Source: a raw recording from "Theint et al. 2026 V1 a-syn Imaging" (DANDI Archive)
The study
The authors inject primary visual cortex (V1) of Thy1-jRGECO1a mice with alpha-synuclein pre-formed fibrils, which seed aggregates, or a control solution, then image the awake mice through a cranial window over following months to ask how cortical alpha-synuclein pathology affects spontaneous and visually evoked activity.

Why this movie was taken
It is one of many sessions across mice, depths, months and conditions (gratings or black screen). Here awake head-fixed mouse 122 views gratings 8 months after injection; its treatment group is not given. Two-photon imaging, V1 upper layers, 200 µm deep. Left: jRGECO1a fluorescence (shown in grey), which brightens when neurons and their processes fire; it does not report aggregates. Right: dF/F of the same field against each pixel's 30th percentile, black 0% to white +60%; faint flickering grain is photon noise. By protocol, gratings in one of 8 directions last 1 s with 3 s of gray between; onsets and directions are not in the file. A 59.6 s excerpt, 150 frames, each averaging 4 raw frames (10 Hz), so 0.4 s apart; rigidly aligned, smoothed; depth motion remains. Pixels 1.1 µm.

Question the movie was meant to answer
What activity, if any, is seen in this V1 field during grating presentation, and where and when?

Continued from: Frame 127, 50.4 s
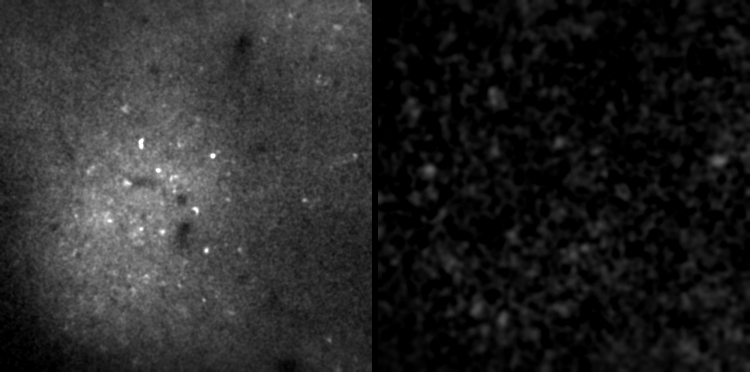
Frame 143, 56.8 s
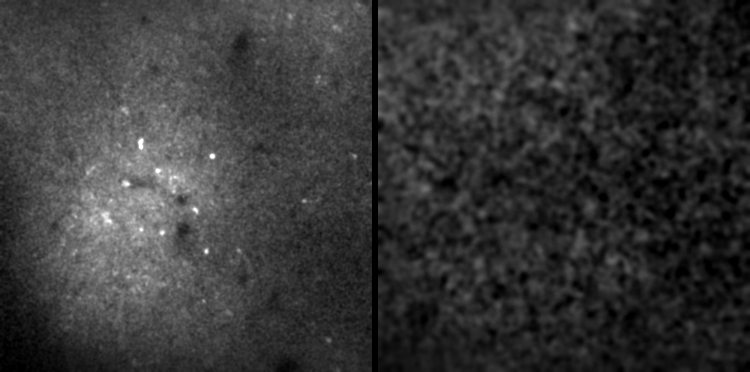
The neuropil swings between near-silence and shared calcium rises, and this stretch suits the 4 s rhythm better than the last. Signal falls below baseline at 51.6 s, rises mainly in the dimmer half at 52.4 s and lingers at 52.8 s, is gone at 53.6 and 54.0 s, makes small off-rhythm bumps at 54.4 and 55.6 s, returns to baseline at 56.0 s, then climbs to a broad elevation near 9% at 56.8 s. Both main highs and the 53.6 s fall come on time, so grating drive probably contributes; the strongest region moves from the dimmer half to the brighter tissue above the cluster, so which inputs dominate differs between cycles, or arousal adds its own pattern.

The cluster's ring-shaped cell brightens at 53.6 s, when the neuropil is silent, is lost at 54.8 s and returns at 55.6 s. Its brighter ring fits spike bursts, though refocusing is not excluded. A site below the cluster active at 15.6 and 31.6 s is raised again at 52.0 s, and another structure within the cluster brightens at 56.0 s for one frame. At 56.8 s compact signals barely exceed the shared rise: no coordinated somatic response accompanies it.

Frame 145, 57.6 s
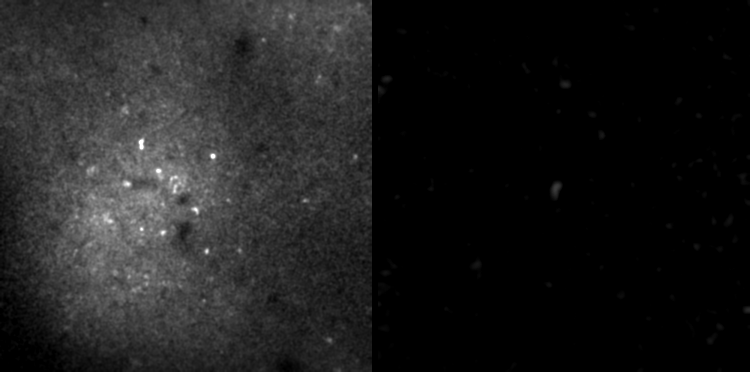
The neuropil keeps its shared calcium rise for one more frame, mainly in the brighter half, then drops below baseline almost everywhere at 57.6 s. Peak and collapse both fall on the 4 s rhythm, as at 5.2 to 5.6, 45.2 to 45.6 and several other cycles, so a grating probably contributed. The loss is no faster than the indicator allows, and the compact bright spots keep their contrast, so shared drive ending is the simplest cause; the brief undershoot may be a pause in tonic input after the grating.

The cluster's ring-shaped cell brightens by about a third at 57.2 s, late in the shared rise, and is still raised by about 20% at 57.6 s while its surroundings go dark. That persistence suits a spike burst with some firing continuing. Its dF/F changes from a compact spot to an elongated patch, so a little refocusing remains possible. A small structure above it brightens only at 57.2 s, which is weaker evidence. No widespread somatic response appears.

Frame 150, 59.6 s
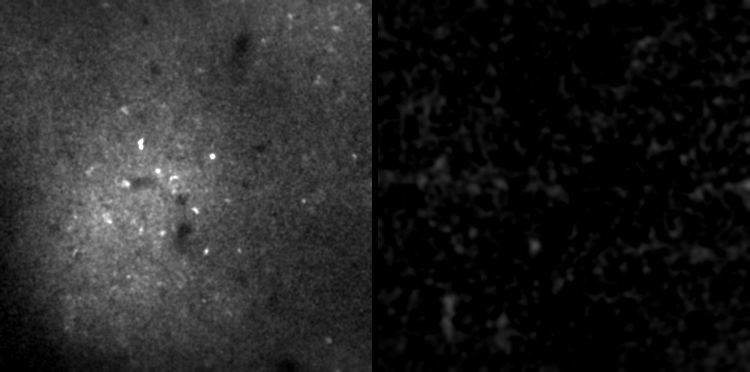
The neuropil ends near baseline, as expected in the gray interval of the cycle. After the 57.6 s collapse, signal recovers faintly from 58.0 s to a small high at 58.8 s that barely passes baseline, is weaker again at 59.2 s and patchy at 59.6 s. This is too small to call a shared response.

The cluster's ring-shaped cell loses most of its residual signal by 58.0 s. A small soma or process far below the cluster is raised at 58.8 s, brightest at 59.2 s as the neuropil falls, and weaker at 59.6 s. This favours local calcium entry, though refocusing remains possible.

Over the minute, the network shows a weak but real response at the grating period: neuropil calcium averages about 8% higher at one point of the 4 s cycle than 0.8 s later, in 13 of 15 cycles. This accounts for about a quarter of the shared variation; the rest is spontaneous or state-driven. A few small structures follow the same cycle, while most somatic events are sparse and staggered. Onset times and directions being unknown, the link to gratings rests on the period. With treatment unknown, none of this can be attributed to alpha-synuclein.

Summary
In V1, thalamic and local cortical inputs drive neurons embedded in a mesh of dendrites and axons; firing admits calcium, which brightens jRGECO1a. In this movie the neuropil carries most of the signal: shared rises of roughly 8 to 18% dF/F last about one to two seconds and separate troughs at or below baseline (for example peaks at 5.2, 9.2, 13.2, 24.8, 42.0 and 56.8 s; troughs at 6.0, 20.0, 34.0 and 57.6 s). Many falls finish within one 0.4 s frame. That is fast enough for real activity, because in Thy1-jRGECO1a cortex the signal halves in 0.11 to 0.18 s (PMC6181368), and compact bright spots change no more at these falls than at other times. Depth motion remains, but probably contributes little.

Somata and processes are active sparsely. A soma below the cluster brightens at 6.8 s with several neighbours, stays raised to 8.0 s, and fires again with part of the same group at 38.8 to 40.0 s. Others fire at 23.6 s, 27.2 s, 29.6 s (the cluster's ring-shaped cell), 36.0 s (two somata flanking the dark gap) and 44.8 to 45.6 s. No response recruits cells across the field, and single-cell activity shows no lasting trend.

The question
Activity is seen, and part of it follows the grating period. Averaged over the 4 s cycle, neuropil calcium across the whole field peaks 0.8 to 1.2 s into each cycle of the excerpt and is about 8% lower at 1.6 to 2.0 s. The peak exceeds this dip in 13 of 15 cycles; the exceptions begin at 28 and 40 s. The cycle explains about a quarter of the shared variation, against 6% expected by chance, and neighbouring periods do not. The same mouse in front of a black screen a month earlier fluctuates as much without this rhythm, while two other grating sessions show it. About 15 small sites, several below the cluster, rise a further few percent at the same phase. Neuropil responding to gratings more reliably than somata is known in mouse V1 (PMC5519560).

Most of the fluctuation is not locked: rises at 6.4, 19.2 and 42.0 s fall off the rhythm and need spontaneous drive or arousal. Because onsets and directions are missing, the grating link is inferred from the period alone; a small grating-triggered movement could add to it, and neither tuning nor an alpha-synuclein effect can be judged.

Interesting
1. The local pattern at 6.8 s returns at 38.8 s, and that at 4.8 to 5.2 s returns at 36.8 s, both close to 32 s later, the time needed for eight gratings. These cells may prefer one direction, if the order is fixed. Confidence is moderate that the patterns recur and low for tuning, since each repeats only once and the 6.8 s group fires about 2 s after the neuropil peak, perhaps after grating offset. The stimulus log and repeated trials would settle it.

2. The shared rises sometimes favour different parts of the field: the brighter half at 42.0 s, the dimmer half at 52.4 s. Inputs or local circuits may engage neighbouring territories separately. Confidence is low, since tilt or uneven depth motion could do this. Motion-corrected volumes, with pupil, running and grating records, would test it.

3. Compact bright spots in the cluster persist all minute, mostly without matching dF/F. jRGECO1a is known to accumulate in lysosomes (PMC4846379, PMC6181368), which is the likeliest explanation; lipofuscin is another. I am fairly sure they persist, but unsure what they are. Emission spectra, fluorescence lifetime and later histology, including LAMP-1 and phosphorylated alpha-synuclein staining, could identify them.

